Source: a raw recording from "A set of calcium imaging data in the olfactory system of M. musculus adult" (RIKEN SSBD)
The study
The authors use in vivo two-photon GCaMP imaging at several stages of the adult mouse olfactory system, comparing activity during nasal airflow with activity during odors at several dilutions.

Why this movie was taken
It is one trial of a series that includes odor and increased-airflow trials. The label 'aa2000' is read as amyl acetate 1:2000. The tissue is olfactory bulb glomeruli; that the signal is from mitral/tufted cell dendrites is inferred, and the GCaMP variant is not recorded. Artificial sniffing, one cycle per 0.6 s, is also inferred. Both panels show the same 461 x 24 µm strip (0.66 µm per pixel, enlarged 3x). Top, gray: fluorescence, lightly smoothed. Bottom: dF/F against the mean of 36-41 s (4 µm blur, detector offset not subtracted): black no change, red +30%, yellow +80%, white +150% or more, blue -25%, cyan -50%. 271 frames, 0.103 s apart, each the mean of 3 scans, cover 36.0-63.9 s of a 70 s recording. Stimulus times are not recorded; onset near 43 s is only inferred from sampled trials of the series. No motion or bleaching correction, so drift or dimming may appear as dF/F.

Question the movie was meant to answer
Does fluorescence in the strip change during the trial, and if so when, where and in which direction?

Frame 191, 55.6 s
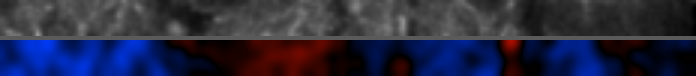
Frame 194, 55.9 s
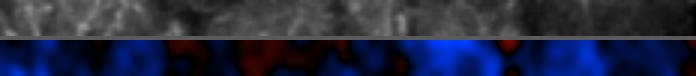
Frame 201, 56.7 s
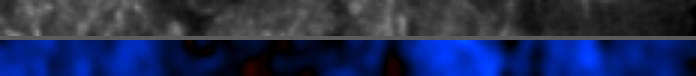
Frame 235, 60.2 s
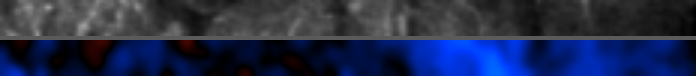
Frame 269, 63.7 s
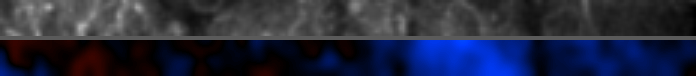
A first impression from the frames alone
The strongest odor responder loses nearly all its sniff rhythm for over 8 s while the end patch keeps its own. After the response the arched tufts stay about 20-24% low with only about a seventh of their pre-odor swing, while end-patch tufts keep cycling every 0.6 s, so sniffing itself has not stopped. In the one airflow-only trial of this strip, known from my notes and not shown here, the arched patch kept more than half of its swing. Odor may temporarily make one receptor channel unresponsive to airflow. Sensory adaptation is established elsewhere as a main source of reduced responses after prolonged odor; tuft inhibition and an unequal focal offset are alternatives.

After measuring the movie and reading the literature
After odor, one glomerulus loses its airflow rhythm
In the one odor trial available, one odor-driven patch of the mouse olfactory bulb fell below its starting level and lost about nine tenths of its sniff-by-sniff flicker for the 8 seconds left in the clip, while a weakly driven patch in the same picture kept most of its flicker.

The tests that would establish a cause could not be run: no second odor trial, axon imaging, nerve stimulation, flow trace or recording beyond 63.9 s was available. One test came out against my own first reading, as told below.

Before odor, most of this olfactory-bulb strip brightens and dims once per artificial sniff. Odor, from about 43 to 55 s, drives the arched and right patches strongly, the mid-left moderately and the left end briefly. Afterwards the arch settles at about two thirds of its starting level and its rhythm falls from 0.080 to 0.010 of baseline, a phase-locked ratio of 0.11 (CI 0.04-0.17). All 6 of 6 post-odor windows lie below all 5 pre-odor ones. The left end keeps 0.87, so sniffing continued. Near-complete loss is thus 1 of 5 rhythmic regions in 1 of 1 odor trials, and 0 of 5 in the airflow-only trial, where the arch keeps 0.54. The right patch, driven about as hard, keeps 0.49 and 0.32 in its two parts, so the arch is an extreme, not a separate kind.

Processing is an unlikely source. Averaging three scans weakens the rhythm equally before and after, smoothing would add neighbours' rhythm, both panels agree, and an injected rhythm is recovered. Lateral drift is sub-pixel and alike in both trials; axial shift was not measured. The excerpt hides recovery, though a small return begins by 60-64 s.

Across five regions, stronger response goes with less retained rhythm, and lost rhythm with deeper undershoot. Within regions the first relation vanishes and the second fails in two. I first argued that missing sniff drive by itself explains the undershoot. Only 3 of 10 region-trials fit, and most odor-trial dips are larger than predicted, so I withdraw that; added inhibition is possible.

Sensory adaptation remains the simplest cause, by inference from published work: prolonged odor weakens odor responses but not responses to nerve stimulation (PMC4585128). Bulb adaptation (PMC8474650), post-odor suppression (PMC13066794) and a nonlinear indicator remain. Odor chemistry is not separated from response size, since airflow evoked a fivefold smaller response and a smaller loss.

The nearest paper opened, PMC13066794, already reports post-odor suppression of responding glomeruli in mitral/tufted dendrites. What is left is the loss of the airflow rhythm itself, not found in the passages read. The probable source paper was unreadable and may plot this trial. I call it a new case of a known kind, in one patch of one trial.

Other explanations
1. Bulbar inhibition or mitral/tufted adaptation after odor (about 35%).
- For: published post-odor suppression (PMC13066794) and bulb-level adaptation (PMC8474650). In the odor trial, 4 of 5 regions dip more than the missing-drive estimate, so some active suppression may be needed.
- Against: the odor-driven mid-left patch returns to 1.00 without a dip.

2. Indicator nonlinearity hiding rhythm at low calcium (contributor about 35%; sole cause under 10%).
- For: lower mean goes with lower swing.
- Against: inner right (0.73) keeps more than outer right (0.77), and the low mean needs its own cause.

3. General response-size or airflow adaptation, not odor-specific (about 40%; overlaps with the best explanation and rival 1).
- For: the airflow trial shows the same regional order, weaker.
- Against: no size-matched trial exists to decide.

4. Focus or drift (under 5%).
- Against: shift of 0.5 px or less, similar in both trials; bright and dim pixels alike.
- For: arch structural correlation dips to 0.84 at 56-58 s, which lost tuft signal would also produce. Axial shift was not measured.

5. Sniffing stopped (under 3%).
- Against: left patch keeps 0.87.
- Not excluded: a slight weakening.

6. Bleaching (under 3%).
- Against: mid-left and one dark gap are stable; the gap beside the arch does fall, 14.6 to 12.3, as scattered patch light would.

7. Rendering, averaging or excerpting (under 3% for the loss).
- Averaging 3 scans (0.103 s) attenuates a 0.6 s rhythm equally before and after. Smoothing mixes neighbours and would add rhythm to the arch, not remove it. Both panels agree.
- The excerpt ending at 63.9 s does hide recovery, so the full duration is unknown.

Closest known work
Nearest: PMC13066794 (opened in passages). Two-photon imaging of mitral/tufted dendrites in Thy1-GCaMP6f glomeruli; glomeruli that respond to odor are suppressed after it, with odor information lasting tens of seconds. Same: tissue, signal, undershoot. Left as new: the loss of sniff-locked rhythm in that period, with an airflow-only trial beside it; I found neither in the passages read.

PMC4585128 (opened). After 30 s of odor, odor responses fall to about 70%, nerve-stimulated responses do not. Differs: tests odor pulses; reduction is uniform across response sizes and smaller.

PMC8474650 (opened in passages). Bulb output adapts as well as input; supports rival 1.

PMC8369031 (review, opened in passages). Adaptation and respiration; no airflow-rhythm result found.

PMC7378796 (opened in passages). Sniff-locking across cell types; no post-odor loss found.

PMC6597857 (opened in passages). Artificial inhalation; clean-air responses in 9.5% of superficial tufted cells.

PMC3610170 (opened in passages). Sniff responses habituate during odor.

PMC7335155 (opened in passages). Mixture antagonism in sensory neurons; not this effect.

PMC4299258 and PMC2278387. Tried, not in the open collection.

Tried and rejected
Withdrawn claims.
- That missing tonic sniff drive is sufficient for the undershoot: 3 of 10 region-trials in range.
- That retained swing is graded position by position with odor response: it holds between 5 regions (rho -0.90), not within them.
- That the arch is uniquely the strongest responder.

Rejected artefacts.
- Lateral drift, with bright-versus-dim pixels.
- Stopped sniffing.
- Bleaching.
- Repeated frames; clipping at most 1.3% of pixels.
- Insensitive measurement: injected rhythm recovered.
- Rendering: second panel agrees; black-level shifts do not matter.
- Rhythm moved to another frequency: none found.

Left open. Indicator nonlinearity; axial focus; response size versus odor.

Literature. Searches 8, 9, 11 and 15-21 found no published loss of air rhythm after odor; a check was refused at the search limit.

